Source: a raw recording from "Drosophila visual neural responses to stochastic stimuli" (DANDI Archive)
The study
The authors image neurons of the motion-detection circuit in the optic lobe of living Drosophila during visual stimulation. They alter ion channel expression in single cell types to ask how the timing of excitatory and inhibitory inputs to the direction-selective T4 and T5 cells sets the speed tuning of motion detection.

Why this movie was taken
It is one recording of many, from a collection comparing Mi1 (an excitatory medulla input to T4) in control and manipulated flies; nobody chose it for what it shows. This female fly has RNAi against the potassium channel slowpoke in Mi1, which carries GCaMP6f (grey, brighter when calcium rises). One fluorescence panel, 930 nm excitation. The clip is an excerpt late in the session (raw frames 10137-10916 of 11577), 195 frames over 0-59.69 s, four raw frames averaged into each, about 0.31 s apart; this assumes 13 Hz, as the file's series header says 3 Hz. The stimulus and its times in this clip are not stored. Stored frames appear already motion-corrected, so black margins and jumps are possible; horizontal stripes or uniform flicker are probably stray stimulus light. Bleaching is not corrected; 1 px smoothing, fixed contrast, gamma 0.9, enlarged 2x. Scale not recorded; the picture may be rotated or mirrored.

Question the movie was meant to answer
Does the calcium signal of the labelled Mi1 neurons change during the clip, and if so where, when and in what pattern?

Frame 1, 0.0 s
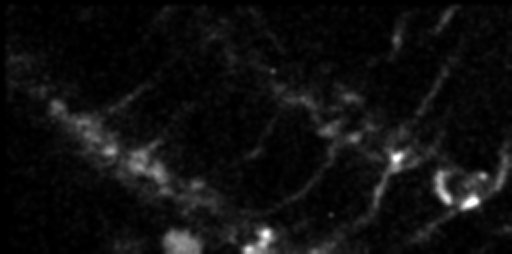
Mi1 neurons carry brightness-increase (ON) signals through the fly's medulla, one cell per visual column, and this field catches pieces of several of them. In the standard circuit, glutamate from L1 inhibits Mi1, so when light rises and L1 releases less, Mi1 depolarizes, calcium enters, and its terminals in the deep medulla release acetylcholine onto T4 dendrites. Mi1 arborizes in distinct layers joined by a thin axon. That plan fits the two oblique bands of patchy varicosities here, with fine neurites running between and beyond them, though I cannot say which band is the output layer. The round body at the edge is possibly a soma; the bright curved profiles near the opposite end are harder to assign.

Slowpoke is the calcium-activated BK potassium channel, which normally helps repolarize the membrane as calcium rises. Knocking it down in Mi1 asks whether it shapes response timing, and through that T4's speed tuning; larger or longer signals would be a reasonable guess.

For now, GCaMP6f is dim in most arbors and strong at a branching node and the curved profiles. One frame cannot separate high calcium from dense expression or better focus, so this is only the baseline.

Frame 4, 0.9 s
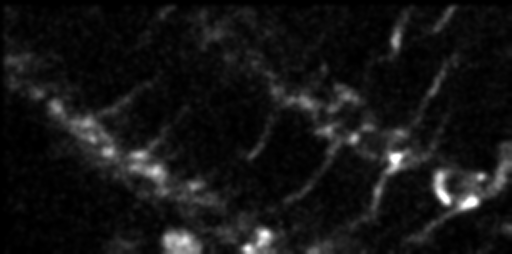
The Mi1 cells brighten together over this first second, so calcium is probably rising across columns. GCaMP6f gains about a quarter in the lower band and node, about 60% in the upper band and a third to a half in the presumed soma and in the long neurite that curves toward the lower band. The more arched curved profile gains about as much as the soma. Terminals, a connecting neurite and a cell body gaining at once, with their outlines in place, fits calcium entry better than a shift of the optical plane, which would brighten some structures while others fade. GCaMP6f is fast enough to report such a rise at this frame interval.

Movement still adds a little: the process near the curved profiles broadens, and the neurite below the node gains almost nothing. Starting from a single frame, I cannot tell whether this is a response beginning or a small fluctuation within a state that was already high.

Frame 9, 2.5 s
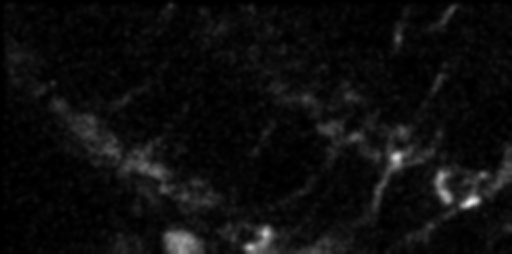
Labelled Mi1 processes lose GCaMP6f signal almost together, in the last 0.6 s. Until 1.8 s the branching node and curved profiles hold or slightly gain brightness. Then the node, both arbor bands, the curved profiles and the neurites between the bands each lose about 35 to 50%, while the presumed soma fades less, by about a fifth.

Such an even loss in structures of very different thickness, all staying in place, fits a calcium fall shared across columns better than movement out of the focal plane, which would take thin neurites first. Excitation has probably stopped: either light dimmed, so that L1 releases more glutamate and hyperpolarizes Mi1, or a stimulus that repeatedly excited Mi1 ended. The soma, remote from the synaptic arbors, would probably respond later. Some blurring of the lower band's varicosities suggests a little movement on top. A low state that lasts would confirm calcium over a brief focus shift.

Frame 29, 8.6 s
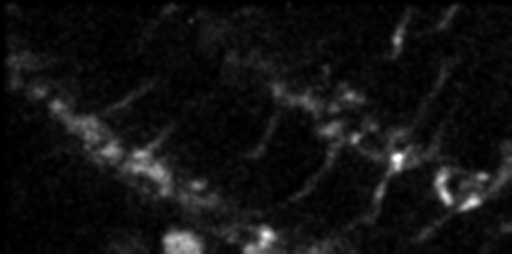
Mi1 arbors stay dim for more than four seconds, sinking slowly to a minimum near 7 s, then regain GCaMP6f signal across columns between 7.4 and 8.6 s. From that minimum the lower band gains about 2.5-fold, the upper band more than threefold, the branching node a little over twofold, and the presumed soma about 2.7-fold, so the cell body takes part as fully as the arbors.

Stray display light in the dark field suggests why. It is nearly steady while the arbors are dim, then begins to flicker at about 7.1 s, just before the calcium rise, with only a small change in its mean. A flickering stimulus would repeatedly release Mi1 from L1's inhibition, whereas a single wide-field brightness step fits less well. The stimulus itself is not recorded, so this is an inference.

Movement still matters at the edges: one process beyond the upper band brightens near 6 s while the arbors are dim, and is weaker as they recover. Without a control fly, slowpoke's effect cannot be inferred.

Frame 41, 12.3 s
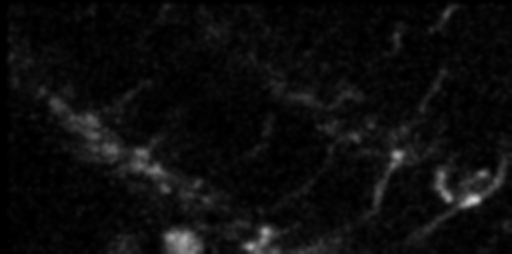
Mi1 arbors hold their raised GCaMP6f signal for about three seconds, then lose about half of it across columns within 0.6 s, between 11.7 and 12.3 s. The node, both bands and curved profiles fall together, the upper band by most, while the presumed soma dims less so far, by about a third. Before that the signal only wavers, dipping slightly at 9.8 and 11.4 s.

This second abrupt fall, about 10 s after the first, makes a shared, stimulus-driven cause more plausible. Stray display light flickered throughout the plateau; if that flicker now ends, Mi1 would lose its repeated excitation and calcium entry would slow. The node keeps its place and loses more signal than the neurite below it, as expected if calcium drops most at synaptic sites, though a slight tilt of the plane could do the same. Movement contributes a little: a process beyond the upper band is clear at 11.7 s and remains visible at 12.3 s, as in the earlier dim phase. Two falls cannot establish a rhythm.

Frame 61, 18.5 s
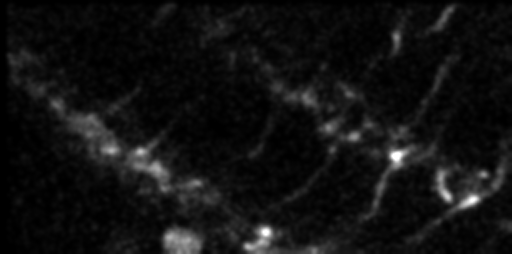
Mi1 arbors go through a second low-calcium phase and then recover, so the signal now looks cyclic. GCaMP6f sinks further after a small rebound in the node and curved profiles at 13.2 s, and is low between 14.2 and 16.6 s except for a brief shared bump at 15.7 s. It then climbs steeply by 17.5 s in the node, both bands and the curved profiles. From 16 to 18.5 s the presumed soma nearly doubles, about as much as the upper band. Rises near 7 and 17 s, after falls near 2 and 12 s, suggest a cycle of about 10 s (if 13 Hz is right).

Stray display light is again nearly steady in the low phase and fluctuates once the signal is up, without much change in its mean. Alternating steady and flickering epochs would therefore explain the cycle better than bright and dark periods, the flicker repeatedly releasing Mi1 from L1's inhibition.

The process beyond the upper band is clear at 18.5 s while the arbors are bright, so it does not simply trade places with them, and a shared calcium rise is well supported. Movement still contributes, as a side branch of the node and the long neurite sharpen unevenly.

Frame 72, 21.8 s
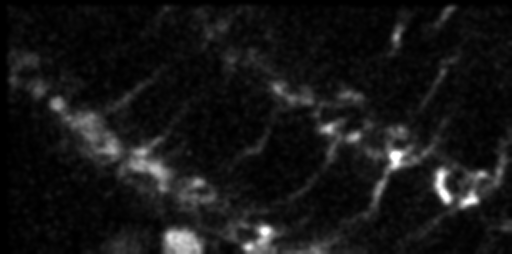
The Mi1 cells stay in their raised-calcium phase across columns. GCaMP6f sags at 19.7 to 20.3 s in the upper band, node and curved profiles, then recovers by 21.8 s, while the lower band varies less. A small dip also came at 9.8 s in the previous bright phase; stray display light keeps flickering here, so such dips may be responses to its slower fluctuations.

Between 18.5 and 21.8 s both bands gain about a third, the node about a fifth and the presumed soma about 45%, so calcium probably continues to build through the epoch, in the cell body too. The gain is not all calcium. The more arched curved profile brightens clearly from 20.6 s, while its neighbour barely changes and the process leaving that neighbour fades, which points to a small shift in focus there.

If the roughly 10 s cycle is real, the next shared fall is due about now; it has not begun by 21.8 s.

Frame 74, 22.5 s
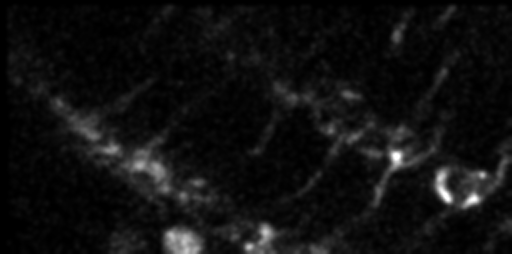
The Mi1 cells begin a third shared loss of GCaMP6f signal, about 10 s after the last and when the cycle predicted it. Both arbor bands dim from 22.2 s and further by 22.5 s: the upper band has lost more than a third, the lower band more than a quarter. The node shrinks to a smaller bright core, while the curved profiles and presumed soma dim somewhat less.

Three falls near 2, 12 and 22 s make a regular shared drive more likely. The stray display light has flickered during each plateau, so the end of a flickering epoch, rather than a simple dimming, probably stops the repeated excitation of Mi1 and slows calcium entry. Loss within 0.6 s is plausible for GCaMP6f once entry stops.

Tissue movement again accompanies it: the node's side branch becomes more continuous as its neighbours fade, and several varicosities change shape. Only a sustained low phase, as after the earlier falls, would separate this from a brief focus shift.

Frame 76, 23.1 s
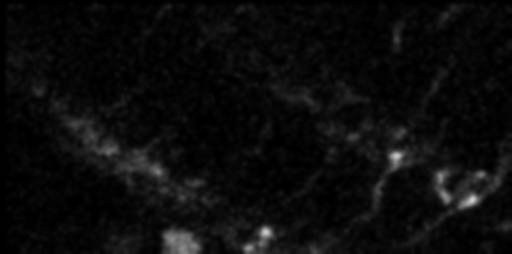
The third calcium loss deepens across the Mi1 cells, making a momentary flicker less likely, though less than a second of decline does not yet make a sustained low phase. GCaMP6f falls stepwise through 22.8 and 23.1 s in both arbor bands, the node and the curved profiles. Upper-band varicosities approach background, while the presumed soma dims less, as in the earlier falls. A decline spread over about a second fits GCaMP6f and residual calcium decaying after entry slows, probably because L1's inhibition has returned.

The neurites show that the plane also shifts. The node's side branch almost disappears by 22.8 s, whereas the neurite below the node can be followed farther by 23.1 s, and the process running away beneath the curved profiles becomes clearer. Falling calcium alone would not reveal new stretches. The node dims in place while its neurite persists, so I favour a shared calcium fall with movement on top; their shares remain unresolved.

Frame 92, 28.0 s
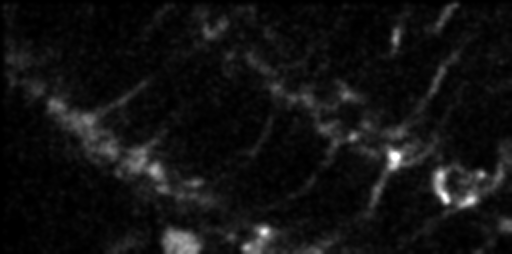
Mi1 cells stay in a low-calcium phase until at least 27.1 s, then regain GCaMP6f signal across columns by 28.0 s. Low signal lasting more than four seconds argues against a brief focus shift. With rises near 7, 17 and now 27 to 28 s, the roughly 10 s cycle holds, split about evenly between high and low. The node's side branch is already visible at 27.1 s, and both brighten in place, as expected if calcium enters the arbors. Both bands and the curved profiles rise too. The presumed soma is brighter already at 26.8 s, and ends well above its low-phase level.

Movement still contributes: neurites on and between the bands sharpen, while the neurite below the node and the process beneath the curved profiles lose their far stretches.

In other work Mi1 calcium peaks after a light step and settles to a lower plateau within about 2 s [PMC6845231]. The plateaus here show no such early peak. Stray display light was nearly steady through this low phase and starts to fluctuate again at about 27.1 s, just before the rise, so epochs of flickering stimulus alternating with a steady screen remain my best reading.

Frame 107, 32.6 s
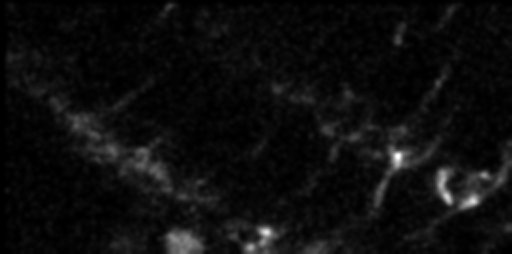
The Mi1 cells hold their raised calcium for about four seconds, then begin a fourth shared fall, about 32 s, again on the roughly 10 s cycle. During the plateau, GCaMP6f wavers in the upper band without steadily declining, and the node and curved profiles are strongest at 32.0 s. A single light step would probably leave a fading response, so this late strength fits continuing excitation, such as a flickering epoch, though the stimulus remains unknown.

By 32.6 s both bands, the node, the curved profiles and connecting neurites dim together. The node's side branch and the curved profiles largely keep their outlines, so falling calcium explains this drop better than a focus shift alone. Movement may still contribute: the long neurite toward the lower band loses much of its length. The presumed soma and processes beyond the upper band also dim, so the loss is not confined to synaptic arbors. Whether it lasts is not yet shown.

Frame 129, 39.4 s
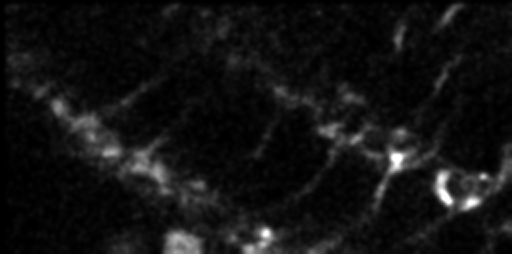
The Mi1 cells complete a fourth low-calcium phase and return to the high state, so the roughly 10 s cycle holds again, with rises near 7, 17, 27 and now 37 to 38 s. GCaMP6f is low from about 34 to 37 s, when upper-band varicosities nearly vanish. The node brightens first, by 37.2 s, while the upper band is still faint. Both bands and the curved profiles rise strongly by 38.2 s, and varicosities gain further by 39.4 s. The node's lead may mean only that a thick, bright structure reveals a small calcium rise sooner.

The spaces between the bands brighten far less than the arbors, so stray display light cannot account for the rise. That light does begin to fluctuate again at about 37.2 s, which fits renewed, repeated release from L1's inhibition. The node and the neurite below it stay in place, but neurites between the bands reappear along more of their length, so refocusing may add to the gain. The presumed soma slightly more than doubles, as the node almost does, but reaches half of its rise about a second after the lower band. Calcium probably builds up more slowly in the cell body, far from the synapses.

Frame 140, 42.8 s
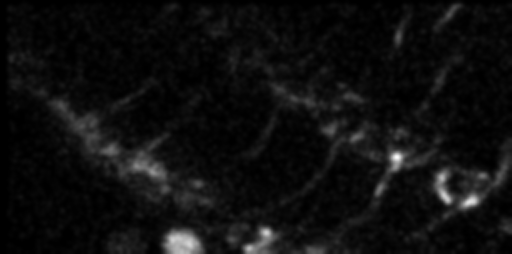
The Mi1 cells hold high calcium until about 42.2 s, then begin a fifth shared fall, again on the roughly 10 s cycle (near 2, 12, 22, 32 and now 42 s). GCaMP6f drops by 42.8 s in both bands, the curved profiles and the node, which shrinks to a small bright core. The node, its side branch and the neurite below it remain traceable in place, so a calcium fall explains the loss better than focus alone. The preceding plateau shows no steady decline, again consistent with continuing excitation, although the node is too bright on this display for its peak to be judged.

The presumed soma brightens late in the plateau and stays fairly bright as the arbors dim. Calcium probably changes more slowly there, far from the synapses, but a plane shift toward its centre could do the same. Processes beyond the upper band fade at 41.2 to 41.5 s and return by 42.2 s while the node stays bright, so movement continues independently of the main cycle.

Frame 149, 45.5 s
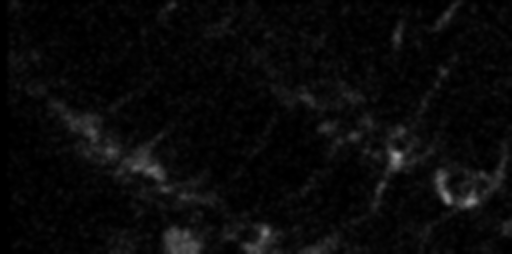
The Mi1 cells sink into a fifth low-calcium phase, so the drop at 42.8 s was the start of a sustained fall rather than a flicker. GCaMP6f declines in steps: the curved profiles briefly brighten at 43.1 s, everything dims by 43.7 s, and the node and curved profiles reach their lowest near 44.9 s. Both bands lose a similar share. About two-thirds of the arbors' loss had come in the first 0.6 s, fast enough for GCaMP6f after calcium entry stops; the rest trails over about two more seconds. Calcium itself probably falls slowly in this tail, through slow clearance or waning entry. Slowpoke's role cannot be judged without a control.

The presumed soma now dims clearly, about half a second after the arbors. That delay fits slower calcium change there, but its mottled look at 45.5 s also allows a plane shift. The long neurite and the node's side branch fragment while a process beyond the upper band persists, so movement may add to some losses. The node and the neurite below it stay in place as they dim, again favouring calcium.

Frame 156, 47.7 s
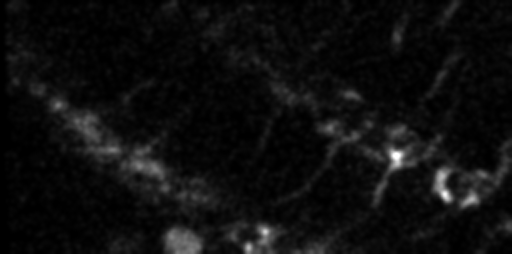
The Mi1 cells leave the fifth low-calcium phase and begin another shared rise by 47.4 to 47.7 s, on schedule after those near 7, 17, 27 and 37 s. The node gains GCaMP6f signal from 47.1 s, then both arbor bands and the curved profiles follow. The node and the neurite below it stay in place, so calcium probably re-enters the arbors as excitation resumes, perhaps with another flickering epoch.

The curved profiles are still dim at 47.1 s as the node brightens. At 39.4 s I suggested that a thick, bright structure may simply reveal a small rise sooner; the curved profiles are thick too, so that explanation now looks incomplete, though local focus could delay them.

A partial brightening at 45.8 to 46.2 s had reversed by 46.8 s, so I do not count it as the rise. The neurite between the bands becomes continuous and the presumed soma smoother by 47.7 s, so refocusing probably contributes as well.

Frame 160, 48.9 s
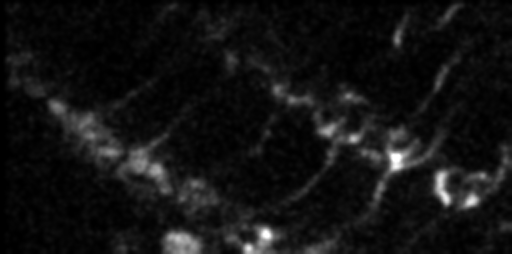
The Mi1 cells complete their fifth shared rise and settle into the high-calcium state, so the increase at 47.4 to 47.7 s was no brief flicker. GCaMP6f dips at 48.0 s in the arbor bands, climbs at 48.3 s, eases at 48.6 s and is strongest at 48.9 s in both bands and the node. The upper band roughly doubles from the dip; the lower band, which had already recovered more of its signal, gains about half. The presumed soma gains about 40%, so calcium rises in the cell body as well as in the arbors and neurites. The node and its branches brighten in place, which fits calcium continuing to accumulate under renewed excitation, probably from the flickering display. The small reversals are too close to frame-to-frame variation to be assigned to single stimulus events.

Part of the final gain is probably refocusing. Two thin neurites rising from the lower band become traceable over longer stretches, upper-band varicosities separate into crisp spots, and processes beyond that band sharpen at 48.9 s.

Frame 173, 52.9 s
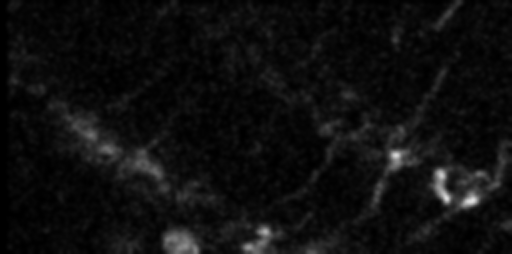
The Mi1 cells hold high calcium for about another three seconds, then begin a sixth shared fall between 52.3 and 52.9 s, on the roughly 10 s cycle. GCaMP6f weakens briefly at 51.4 to 51.7 s and recovers by 52.3 s, so that dip is only a fluctuation. The later fall is larger: the upper band loses about two-thirds of its signal, the node and lower band about half, and the node's side branch nearly vanishes. The presumed soma loses about 40%, and the curved profiles keep more. Six falls spaced 9.6 to 10.5 s apart favour an external, timed drive over irregular brain movement.

The stray display light supports this. Its flicker stops as calcium falls, and from 52.3 s it stays brighter and steady. A fall under brighter, steady light argues that the flicker, not the mean light level, was holding Mi1 calcium up.

Movement again contributes. The process beneath the curved profiles becomes clearer by 52.0 to 52.3 s, before the fall. But the node and the neurite below it dim in place, so I still favour calcium for most of the loss. Whether it lasts is not yet shown.

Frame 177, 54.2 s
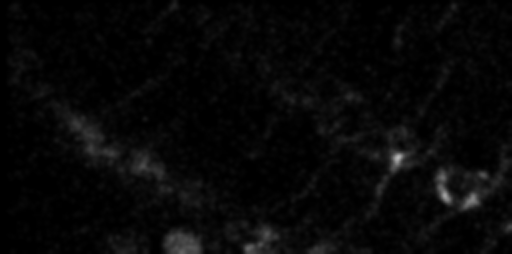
The Mi1 cells sink further into their sixth low-calcium phase, so the drop at 52.9 s was no brief flicker. The decline spreads over at least another second. GCaMP6f weakens further in both bands, the curved profiles and the presumed soma, which keeps falling by about a third up to 53.8 s; the node loses less at this stage.

At 54.2 s the stray display light falls abruptly, to well below any earlier level, so the screen probably went dark after about two seconds of steady brightness. Part of the extra dimness of the faint upper band at that moment is this lost light rather than lost calcium. The stimulus programme has probably ended, which would remove the drive behind the cycle.

The curved profiles trailed the node in the first part of this fall, as they did in the rise at 47.1 s, but by 54.2 s they have dimmed about as far. Such a lag could fit a compartment where calcium builds up and clears slowly; local focus remains an alternative.

The long neurite nearly vanishes at 53.2 s and is faintly traceable by 54.2 s, while the node's side branch strengthens by 53.8 s and then weakens, so the tissue still moves a little.

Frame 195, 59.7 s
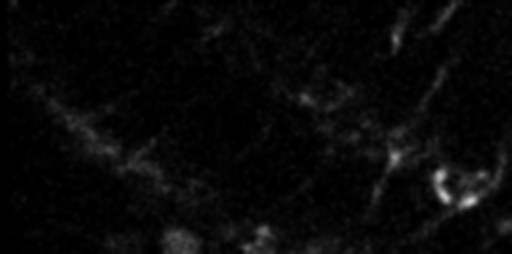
The Mi1 arbors miss the rise expected near 57 s, and the roughly 10 s cycle does not continue to the end of the clip. The likely reason is that the display is off: stray light stays at its new low level from 54.2 s onward, without flicker. GCaMP6f gains only modestly in the node, near 56 and 57.8 s, and then falls back. Both bands and the presumed soma stay at or below their lowest earlier levels, apart from a few crisper upper-band varicosities near the end. Losing the cycle with the display light supports a stimulus-driven rhythm over one generated by the Mi1 cells.

The curved profiles instead brighten strongly at 54.5 s, within a frame of the light going out, and more than double by 55.1 s while the node does not change. They stay bright to about 58 s and then dim. They keep their usual shape and place, so a local calcium rise is more likely than a tilt of the plane, perhaps a response to light going off in a different labelled cell or process. It happened once, and the process leaving them brightens too while processes elsewhere change visibility, so movement triggered at the same moment is not excluded. So fast a rise does not fit a slow calcium compartment.

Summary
Mi1 neurons relay brightness increases: in the standard circuit, rising light releases them from L1's glutamatergic inhibition, calcium enters their layered arbors, and their terminals excite T4. GCaMP6f shows these Mi1 cells alternating between high and low calcium, with columns changing almost together. Calcium fell near 2, 12, 22, 32, 42 and 52 s, and recovered near 7, 17, 27 to 28, 37 to 38 and 47 to 48 s. Each state lasted about five seconds, if 13 Hz is right. Signal was about 2 to 2.7 times higher in the high state in both arbor bands, the branching node and the presumed soma alike; the soma usually changed slightly later. High phases showed no steady decline. Stray display light flickered during the high phases and was nearly steady, at almost the same mean, during the low ones, so repeated excitation by flicker epochs is the likely drive. At 54.2 s that light dropped and stayed low; the rise due near 57 s did not come, and the arbors were still weak at 59.7 s. Small brain movements altered which neurites were visible, so exact sizes are uncertain.

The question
Largely answered. Mi1 calcium changes in a shared cycle of about 10 s across both bands, the node and the presumed soma. The signal is high at 18.5, 28.3 and 48.9 s, and low at 14.5, 34.8 to 36.9, 44.9 and 59.7 s. Outlines stay in place as they dim and brighten, which supports calcium over focus. The match with display flicker, and the missed last rise after the display darkened, make these very probably visual responses, although stimulus times are not stored. I cannot tell ON from OFF within the flicker. Two control clips from the dataset showed other views and stimuli, so slowpoke's effect remains unknown.

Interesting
1. Mi1 calcium stays high for four to five seconds under flicker and shows no early peak, whereas after a light step it settles to a lower plateau within about 2 s in other work [PMC6845231]. When flicker stops, most of the signal goes within about 0.6 s, with a slower tail (42.2 to 44.9 s). I am fairly sure of the plateaus and the fast fall, unsure what causes the tail or whether slowpoke loss prolongs it. The same flicker epochs and single light steps in knockdown and control flies, with voltage imaging, would test this.

2. The curved profiles brighten without the node at 54.5 s, within a frame of the display going dark, and are still above their usual low-phase level at 59.7 s. They could belong to another labelled cell that responds to light going off. It happened once, so my confidence is low to moderate. Repeated light-off steps with fast volumetric imaging and a calcium-insensitive red marker would decide, and sparse labelling would identify them.

3. The presumed soma swings about as much as the arbors but usually later, by up to a second (37.8 to 38.9 s in the lower band and soma). Calcium or voltage signals may spread to the cell body with a delay. I am fairly sure of the size, less so of the delay, as the body has not been traced to these arbors. Faster imaging of arbor and soma in one traced cell would test it.

4. In one other fly of the dataset, with para knocked down in Mi1, shared bursts lasting a few seconds continued at irregular intervals after its display went dark. So Mi1 populations may also produce slow episodes without light; here the regular timing and the stop at darkness argue for the stimulus. Long recordings in darkness would show how common this is.

